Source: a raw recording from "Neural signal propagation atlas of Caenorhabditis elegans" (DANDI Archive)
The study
The authors activate head neurons one at a time with light in immobilized but awake C. elegans, image calcium across the head, and compare how activity propagates with the anatomical wiring.

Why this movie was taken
It is one excerpt of many recordings collected to build the atlas, not chosen for what it shows, so it may be uneventful. Worm 31 is a young adult, wild-type background (AML462), with nuclear GCaMP6s (brighter when calcium is higher) and the light-activated actuator GUR-3/PRDX-2 throughout its neurons. Left: fluorescence; small spots are neuronal nuclei, much larger blobs probably not neurons. Right: change relative to the first 7 s, orange up, blue down, saturating at ±100%, each frame averaged with the one before. Two-photon pulses: 7.6 to 8.1 s aimed at URXL (ring 67% from left, 58% from top of each panel); 38.4 to 38.9 s at an unidentified neuron (71%, 58%). The ring appears 3 s before a pulse and is red during it. There are 119 frames, about 2 per second, 0 to 58.99 s. Each is a maximum projection of about 25 planes, so depth is lost. No motion or bleaching correction: movement gives paired orange and blue edges, and a flash only during a pulse may be laser artefact. Scale not recorded; the view may be rotated or mirrored.

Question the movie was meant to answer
Does calcium change in the targeted neuron or in other neurons around each pulse, and if so where, when and in which direction?

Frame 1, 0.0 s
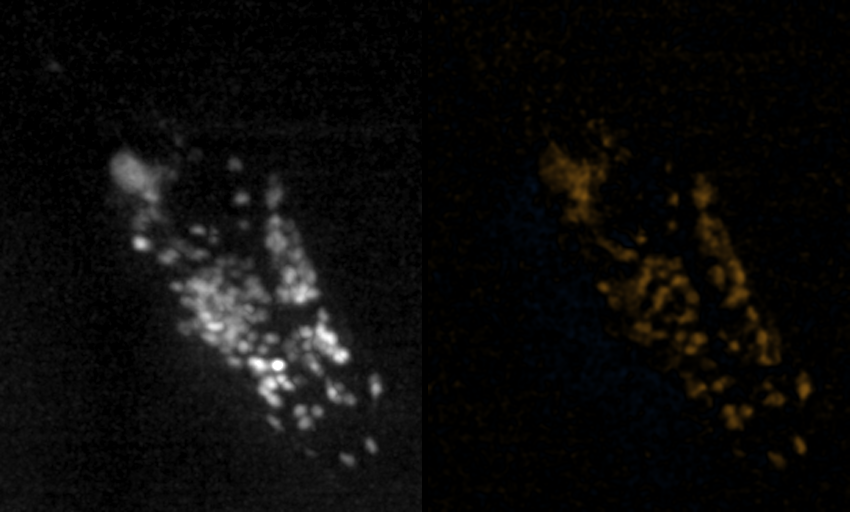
The system is the head nervous system of an awake, immobilized young adult worm. Its neurons are packed into ganglia around the pharynx and nerve ring, where most of their processes meet and signal through chemical synapses, gap junctions and released neuropeptides. GCaMP6s sits in the nuclei, so each small spot reports one neuron's calcium after it spreads from the cytoplasm, a slowed readout of activity. The nuclei form dense clusters separated by darker, nucleus-poor gaps, which probably hold neuropil or pharynx. The large diffuse body at one end is probably not a neuron.

The experiment will excite URXL, at one end of the elongated cluster, through GUR-3/PRDX-2. URX neurons are known from other work to be tonically active oxygen sensors, joined to RMG by gap junctions and reciprocal synapses [PMC4440410]. The question is whether driving one raises its own calcium and whether others then rise or fall.

No pulse has been given, so this is spontaneous activity. Nuclei differ in brightness, but that mixes resting calcium with sensor expression and overlap in depth. Nearly all nuclei, and the non-neuronal body too, sit modestly above their 7 s average. A rise shared by a non-neuronal body more likely reflects how this single volume was sampled than coordinated firing.

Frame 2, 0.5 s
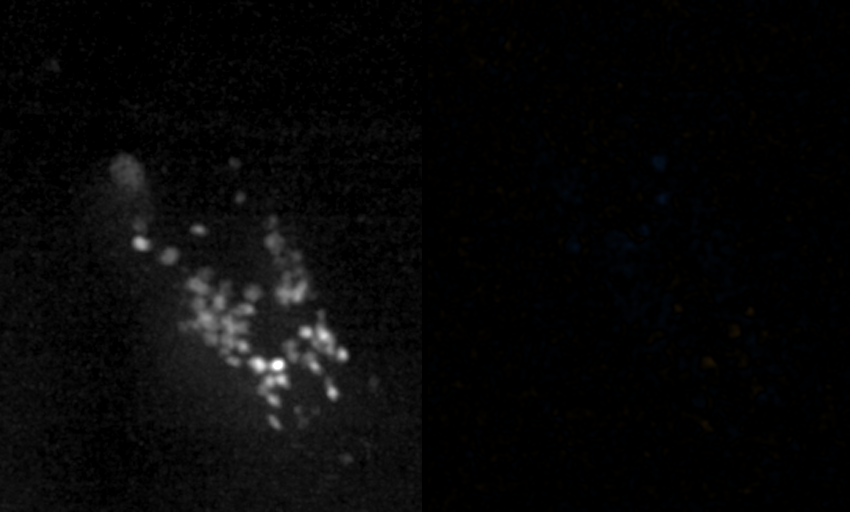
The neurons probably did not change their activity here; the two volumes seem to sample different depths of the head. Many nuclei fade or vanish together within half a second, including a trio beyond the brightest pair and much of the dense ganglion, while that brightest pair and its near neighbours stay bright and in place. Calcium falling in so many cells would have to clear from the nuclei and unbind from GCaMP6s, which usually takes about a second or longer, and bleaching should not erase some nuclei while sparing others.

If successive focal sweeps cover different planes, the pattern should alternate. The change map, which averages this volume with the last, is almost blank, so it shows no convincing rise or fall in any one neuron. URXL has not been stimulated, so no response is expected yet.

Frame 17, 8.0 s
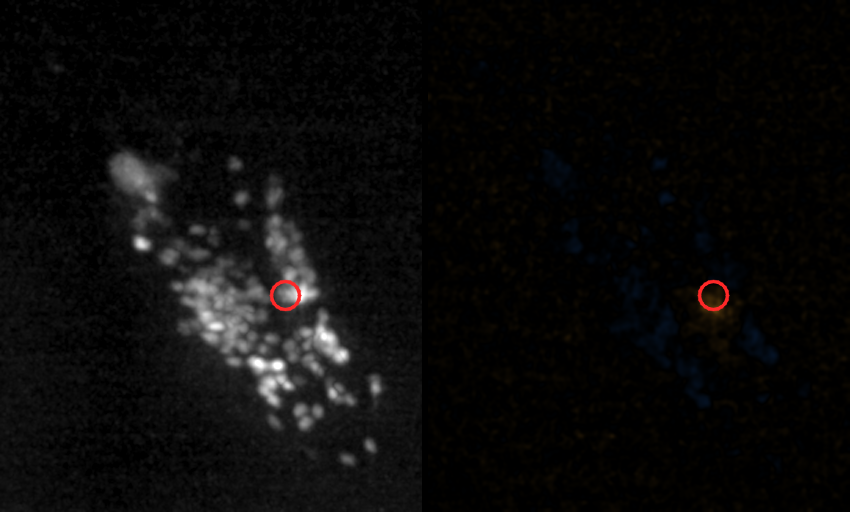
URXL is now receiving its pulse, which should drive GUR-3/PRDX-2 to depolarize it and let calcium enter, but a neuronal response is not yet established. The rise at the target is faint and diffuse, spilling into the nucleus-poor gap and onto the nuclei beside it instead of filling one nucleus, so laser-excited fluorescence probably contributes. A real URXL response should outlast the pulse in its nucleus, since calcium must build up, reach the nucleus and then clear over seconds.

Many other nuclei dip slightly at the same time, but so does the large, probably non-neuronal body, and only in the sparse volume at 7.5 s; in the dense volume at 8.0 s that body and most nuclei are at baseline. That argues against widespread synaptic inhibition and favours shared sampling.

Before the pulse, the neurons showed no lasting change. Brief increases around 3 s in a few nuclei away from the dense ganglion followed paired edges and were gone by 4 s, fitting a small movement better than firing. Dense and sparse nuclear patterns alternate volume by volume, supporting alternating depth sampling.

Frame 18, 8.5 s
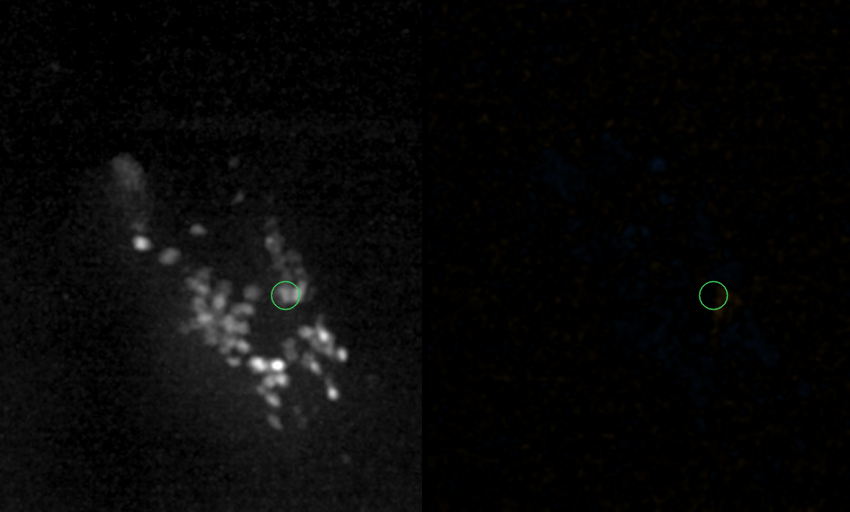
URXL shows no clear calcium rise just after its pulse, and the diffuse glow around it has almost gone. Its nucleus is back at the level it had in earlier volumes of this depth pattern, and because the map still averages in the last volume of the pulse, the weak trace at the edge of the target and the nuclei beside it may be left over. Calcium bound to GCaMP6s in a nucleus usually takes a second or more to clear, so this rapid loss supports light excited by the laser over a neuronal response. It does not rule out a response: GUR-3/PRDX-2 may depolarize the cell gradually, and calcium still has to reach the nucleus, so the next few seconds are the better test.

The other neurons give no sign of propagated activity. Many nuclei drop out of the raw view together, but this is the sparse depth pattern returning, and the slight shared dip is fading too, which weakens inhibition further as an explanation.

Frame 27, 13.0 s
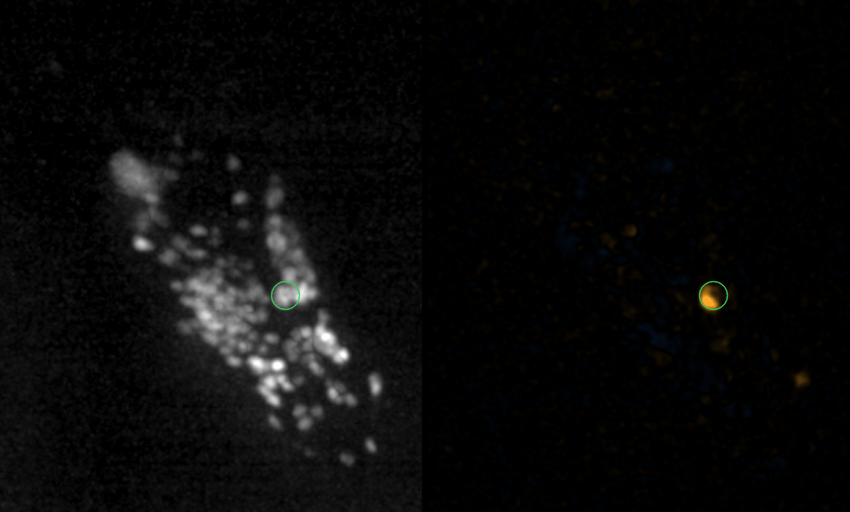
URXL now appears to be responding, some seconds after its pulse. The nucleus in the target stays near baseline until about 9.5 s, is clearly rising by 10.5 s and climbs steadily to about twice its baseline at 13 s. The rise is centred on the outer half of the target, away from the rest of the elongated cluster, has no matching dip beside it and persists through both dense and sparse depth patterns, so neither leftover laser light, movement nor sampling explains it well.

GUR-3/PRDX-2 probably depolarized the cell, letting calcium enter, perhaps through voltage-gated channels, and then reach the nucleus. The lag is 2 to 3 s; in I2 neurons the native GUR-3 response to blue light is almost immediate [PMC9521893], so the slow build-up may lie in the cell or its nucleus. A URXL pulse in another worm of this dataset (rec_16073440) gave a similarly delayed rise, which makes spontaneous activity less likely. Nuclei just beside the target stay 15 to 20% brighter until about 11 s, so the pulse may have reached them weakly.

One isolated nucleus, at the end of the head away from the large non-neuronal body, also brightens, faintly at 12 s and more clearly at 13 s. Starting after URXL, it could be a downstream neuron, but timing alone cannot show a connection. Other nuclei show only weak, scattered changes, so there is no sign of broad propagation.

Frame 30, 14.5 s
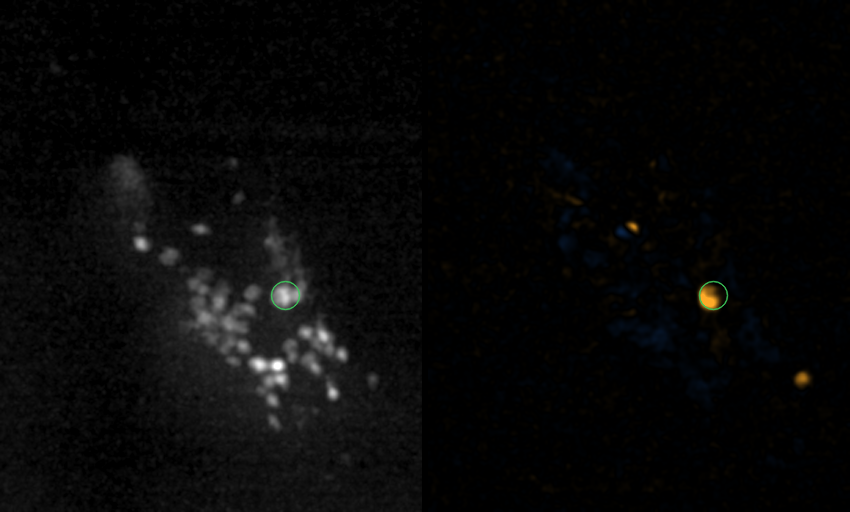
URXL's calcium is still high and probably still climbing, about six seconds after its pulse ended. More of its nucleus now sits strongly above baseline, and it stands out more from its neighbours than in the previous sparse volume. The actuator's effect, or the cell's own excitability, therefore seems to outlast the light; URX's known capacity for tonic signalling would fit this.

The isolated nucleus first noted at 12 s also keeps strengthening. Its rise is compact, has no paired dip and persists across both depth patterns, so a real calcium increase is now more likely. URXL could be driving it through synapses or neuropeptides, but shared input or spontaneous activity remains possible.

Near the dense ganglion, a sharp rise and dip appear side by side at 14.0 s as one nucleus shifts, so this is movement. Weak decreases across the ganglion extend to the large, probably non-neuronal body, so they do not establish inhibition.

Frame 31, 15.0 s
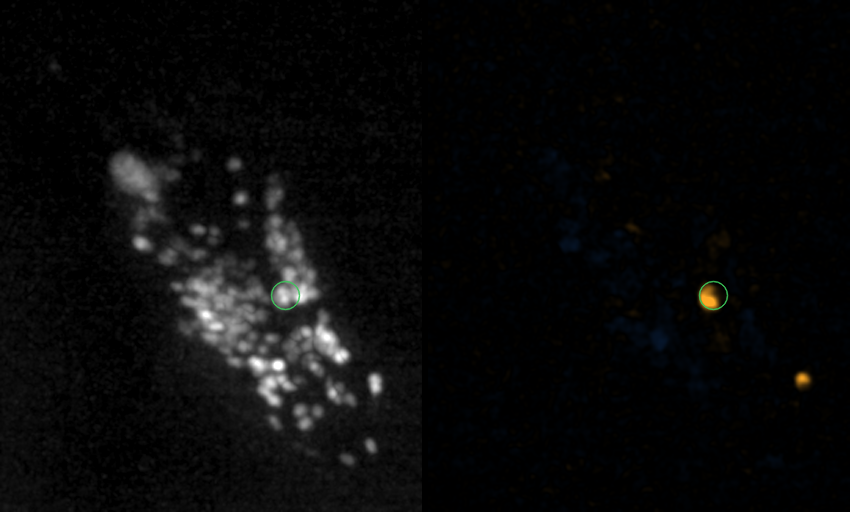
URXL's calcium is still climbing slightly about seven seconds after its pulse. Against the dense volume a second earlier, the brightest part of its nucleus goes from about 2.6 to 2.8 times baseline; the change map is near its ceiling there, and so cannot show the gain. The rise is centred on the half of the target away from the rest of the elongated cluster, while the other half has risen much less. That suggests one responding cell, probably URXL, although a closely packed neighbour is not excluded.

The distant neuron is climbing faster, from about 2.2 to 2.6 times baseline over the same second. In this volume it appears to abut another nucleus, which is not rising. Its continuing increase supports real neuronal activity but still cannot separate drive from URXL from shared or spontaneous activity.

The paired change near the ganglion has almost vanished, supporting brief movement. Weak, patchy decreases persist there without establishing inhibition, and activity has not visibly spread more widely.

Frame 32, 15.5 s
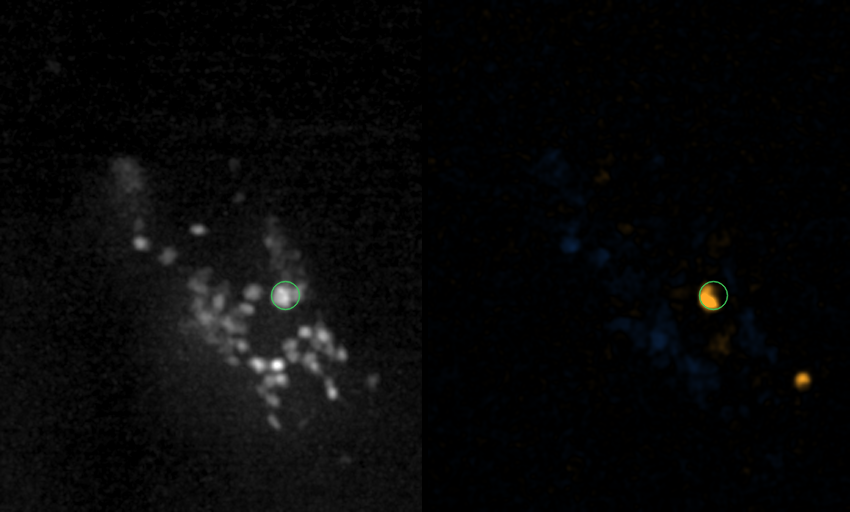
URXL's calcium is still high and gaining slightly about seven and a half seconds after its pulse, with no sign yet of clearing. Its presumed nucleus stays among the brightest in this sparse volume while its neighbours in the elongated cluster fade, so probably one cell, or a tightly packed pair, holds the rise. Compared with the last sparse volume, at 14.5 s, its brightest part has gone from about 2.3 to 2.5 times baseline. Calcium entry probably still slightly exceeds removal, through lingering actuator signalling or URX's own excitability.

The distant neuron also stays elevated. Its nucleus is always faint in sparse volumes, but here it is still about 1.8 times its own sparse baseline, so the rise holds at both depths and its fading from half a second ago is sampling, not calcium falling.

Weak decreases look slightly broader, but they still include the non-neuronal body, so inhibition remains unsupported, and no clear new neuron has joined.

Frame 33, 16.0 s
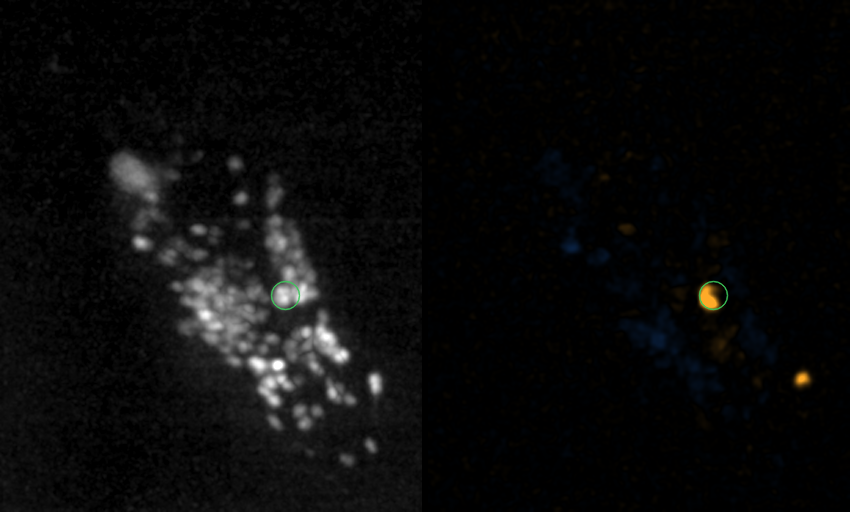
URXL's calcium is still edging upward about eight seconds after its pulse, with no clearance visible. In matched dense volumes its brightest part goes from about 2.8 times baseline at 15.0 s to 3.0 now, and the rise keeps the same position in the half of the target away from the rest of the elongated cluster. After one brief influx, calcium would normally have begun to clear by now, so entry is probably continuing, through lingering actuator signalling or URX's own excitability.

The distant neuron is bright again now that its depth is well sampled, and it too is still climbing, to about 2.75 times baseline. Its rise sits on one member of a touching pair of nuclei, so probably one cell is active.

A weak increase persists among nuclei across the gap from URXL, but it is too faint and diffuse to call a recruited neuron. In the dense volumes the non-neuronal body is steady, so most of the shared decrease comes from sparse sampling; a few nuclei along the dense ganglion's edge are about 20% down even so, but they were slipping before the pulse. Neither broader propagation nor inhibition is established.

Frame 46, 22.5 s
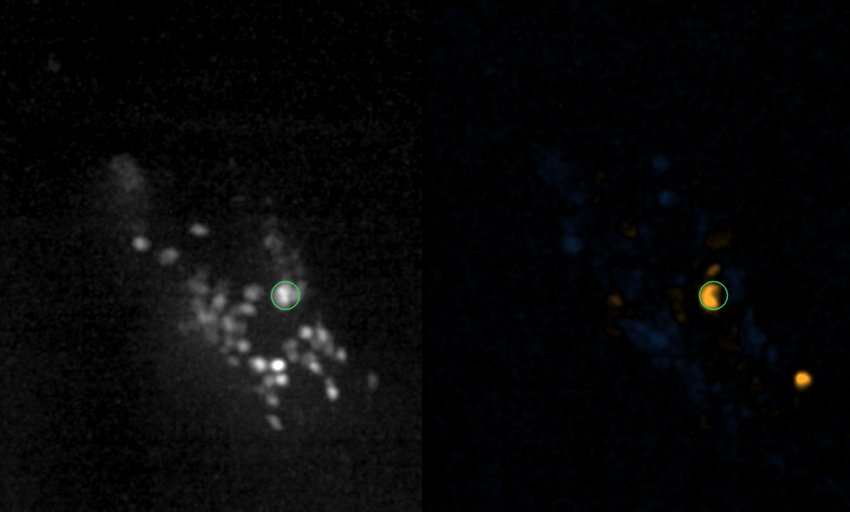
URXL's calcium stays high about 14 seconds after its pulse. Signal across the target holds at roughly twice baseline, but it is shifting: the outer half, which rose first, eases from its peak near 16 s, while the half nearer the rest of the elongated cluster keeps climbing to about twice baseline. Two lobes are visible in the dense volumes, so a second, tightly packed cell may be joining, or one nucleus may be unevenly sampled. A single brief calcium influx would probably have cleared by now, so entry seems to be sustained, through persistent actuator signalling or URX's own tonic excitability.

The distant neuron rises to about 3.6 times baseline near 21 s, with no proof that URXL drives it. A weaker, compact rise beside URXL in the elongated cluster appears by 18 s and reaches about 1.5 times baseline, so a neighbouring neuron is probably joining. A patch farther along the cluster rises over the same seconds, though its nuclei overlap.

A few nuclei in the dense ganglion are up by about 30% in dense volumes. The shared decreases nearly vanish by 18 to 19 s and return now, including in the non-neuronal body, so they mainly follow depth sampling. A sharp spot well outside the ganglia at 19.0 s is gone by 20.5 s and is probably not neuronal.

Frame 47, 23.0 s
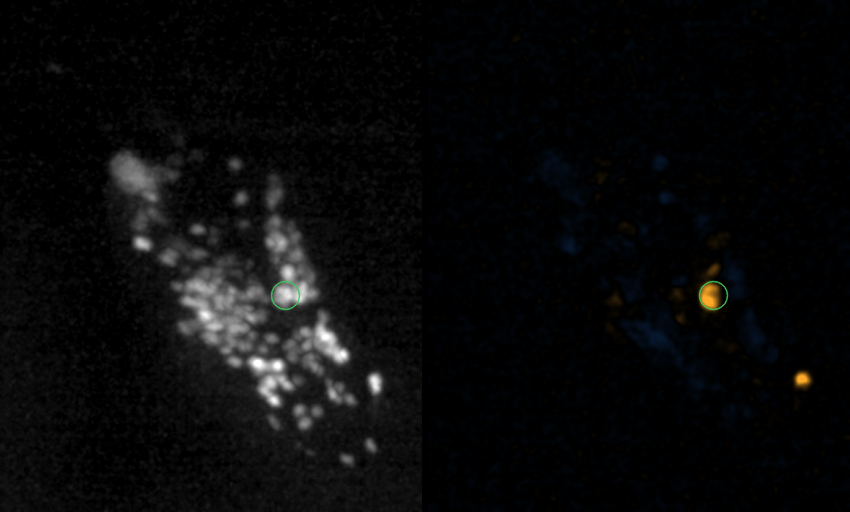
URXL's calcium is still on its plateau about 15 seconds after the pulse, with no visible clearance. The strong rise keeps almost the same size, and the small difference in its outline is within the alternation between depth patterns. Calcium entry therefore probably still matches removal, though this cannot separate lingering actuator signalling from URX's own tonic excitability.

The dense volume does strengthen the case for a neighbouring neuron. A distinct bright nucleus now lies just outside the target in the elongated cluster, where the weaker compact rise sits, so that rise is less likely to be only URXL's fluorescence spilling over. Whether URXL excites this cell, or the pulse also reached it, remains open.

The distant neuron stays strongly elevated; its nucleus, faint half a second ago, is bright again because its depth is sampled. The weak decreases still include the non-neuronal body, and no further neuron has clearly joined.

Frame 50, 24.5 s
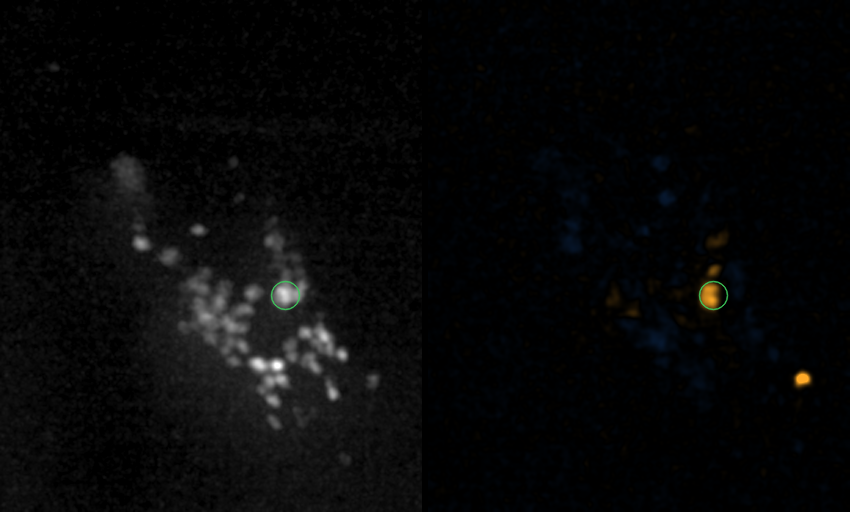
URXL keeps its calcium high about 16 seconds after the pulse. Its rise looks slightly weaker at 24.5 s than a second earlier, but many other nuclei and the non-neuronal body are dimmer too, so this is probably sampling, not the start of clearance. Calcium entry therefore still seems to keep pace with removal.

The neighbouring neuron in the elongated cluster also holds its weaker rise, near 1.6 times baseline. Its nucleus is distinct only in the dense volumes, at 23.0 and 24.0 s, so the evidence for it comes mainly from that depth. Farther along the same cluster, the second patch looks faint at 23.0 s and fuller by 23.5 s, but it has been raised to about 1.4 to 1.6 times baseline in dense volumes for some 8 s, so its flicker is sampling. Another cell there is probably active, through coupling with URXL, shared input or its own drive, but its nuclei overlap.

The distant neuron stays strongly elevated. Small rises at the edge of the dense ganglion remain weak, and the shared decreases still do not establish inhibition.

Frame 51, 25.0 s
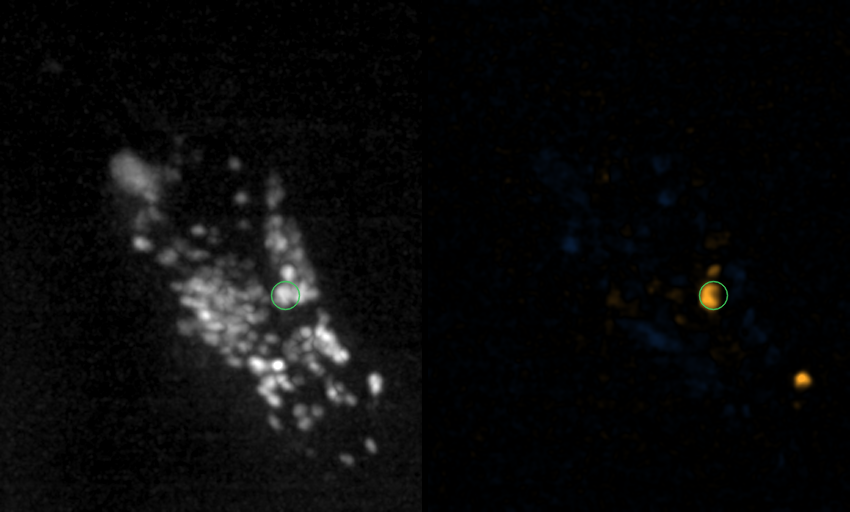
URXL's calcium remains on its plateau about 17 seconds after the pulse. The dimming at 24.5 s did not continue: as the dense depth pattern returns, URXL's rise is at least as full as before, which supports sampling over the start of clearance. Entry therefore probably still balances removal, whether through lingering actuator signalling or URX's own tonic excitability.

The neighbouring neuron again appears as a distinct bright nucleus just outside the target and keeps its rise near 1.6 times baseline, so a second active cell remains likely. It began to rise only about 7 s after the pulse, which fits indirect recruitment better than direct light, without excluding it. The patch farther along the cluster looks fainter in the map, but this is within the flicker between volumes, and its dense-volume signal remains above baseline.

The distant neuron stays strongly elevated, and its nucleus is bright again at this depth. Rises in the dense ganglion remain scattered, and weak decreases still include the non-neuronal body, so neither wider propagation nor inhibition is established.

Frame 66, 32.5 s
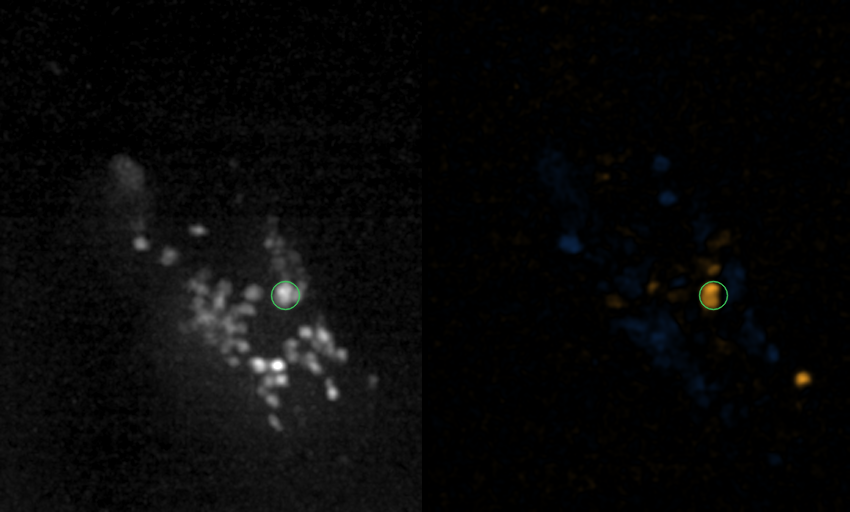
URXL still holds raised calcium about 24 seconds after its pulse, but slow clearance is starting. Signal across the target stays near twice baseline to about 30 s, then slips in both depth patterns to about 1.8, so sampling alone does not explain it. Calcium entry may now be falling behind removal, as actuator signalling or URX's own excitability wanes. The distant neuron drops from about 3 times baseline at 26 to 29 s to about 2.4 by 31 s.

Within the elongated cluster, the neighbouring neuron peaks near 1.65 times baseline around 30 s and begins to ease, and the patch farther along stays raised, its map signal flickering with depth. A nucleus between these two starts to rise.

Across the gap, at the edge of the dense ganglion nearest URXL, one compact nucleus rises from about 25 s to roughly 1.5 to 1.7 times baseline, in dense and sparse volumes alike. It is a new active neuron, but coming some 17 s after the pulse it could be spontaneous as easily as driven.

Paired edges near the non-neuronal body at 27.5 s indicate brief movement. The returning decreases include that body, so inhibition is still unsupported, although one nucleus near it has drifted down to about 0.75 of baseline.

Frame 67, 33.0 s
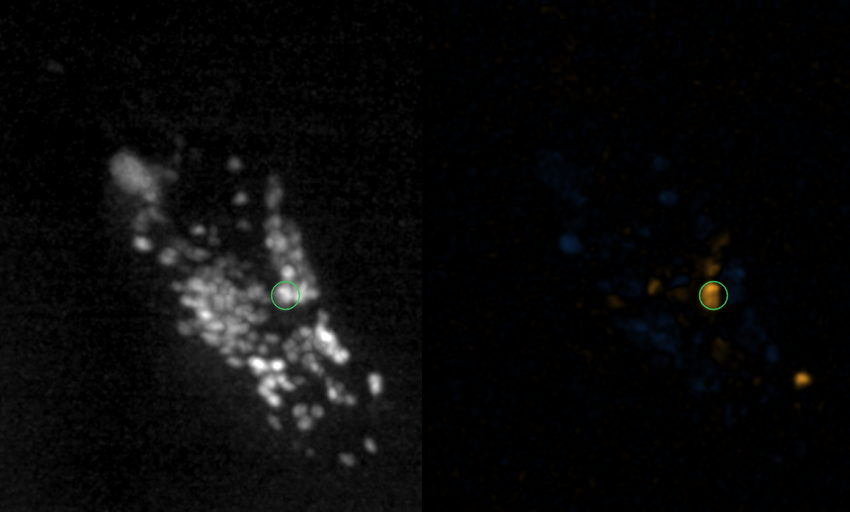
URXL still holds raised calcium about 25 seconds after its pulse, and its slow decline continues. In matched dense volumes the signal across the target is about 1.84 times baseline now, against nearly 2 at 30 s, which fits calcium removal beginning to outpace entry. The last half-second's step is no larger than the flicker between depth patterns; the trend over several volumes is what supports clearance.

The neighbouring neuron reappears as a distinct bright nucleus just outside the target and keeps a weaker rise, so a second raised cell in the elongated cluster remains likely. The faint patch farther along that cluster persists too, but its nuclei overlap. The distant neuron also remains elevated, at about 2.3 times baseline; its nucleus is bright again because its depth is sampled, not because calcium surged.

One compact nucleus at the edge of the dense ganglion facing URXL holds a distinct rise, about 1.6 times baseline; the other rises there stay weak and scattered. The shared decreases fade in the non-neuronal body as well, so inhibition is not supported, though one compact nucleus near that body stays down.

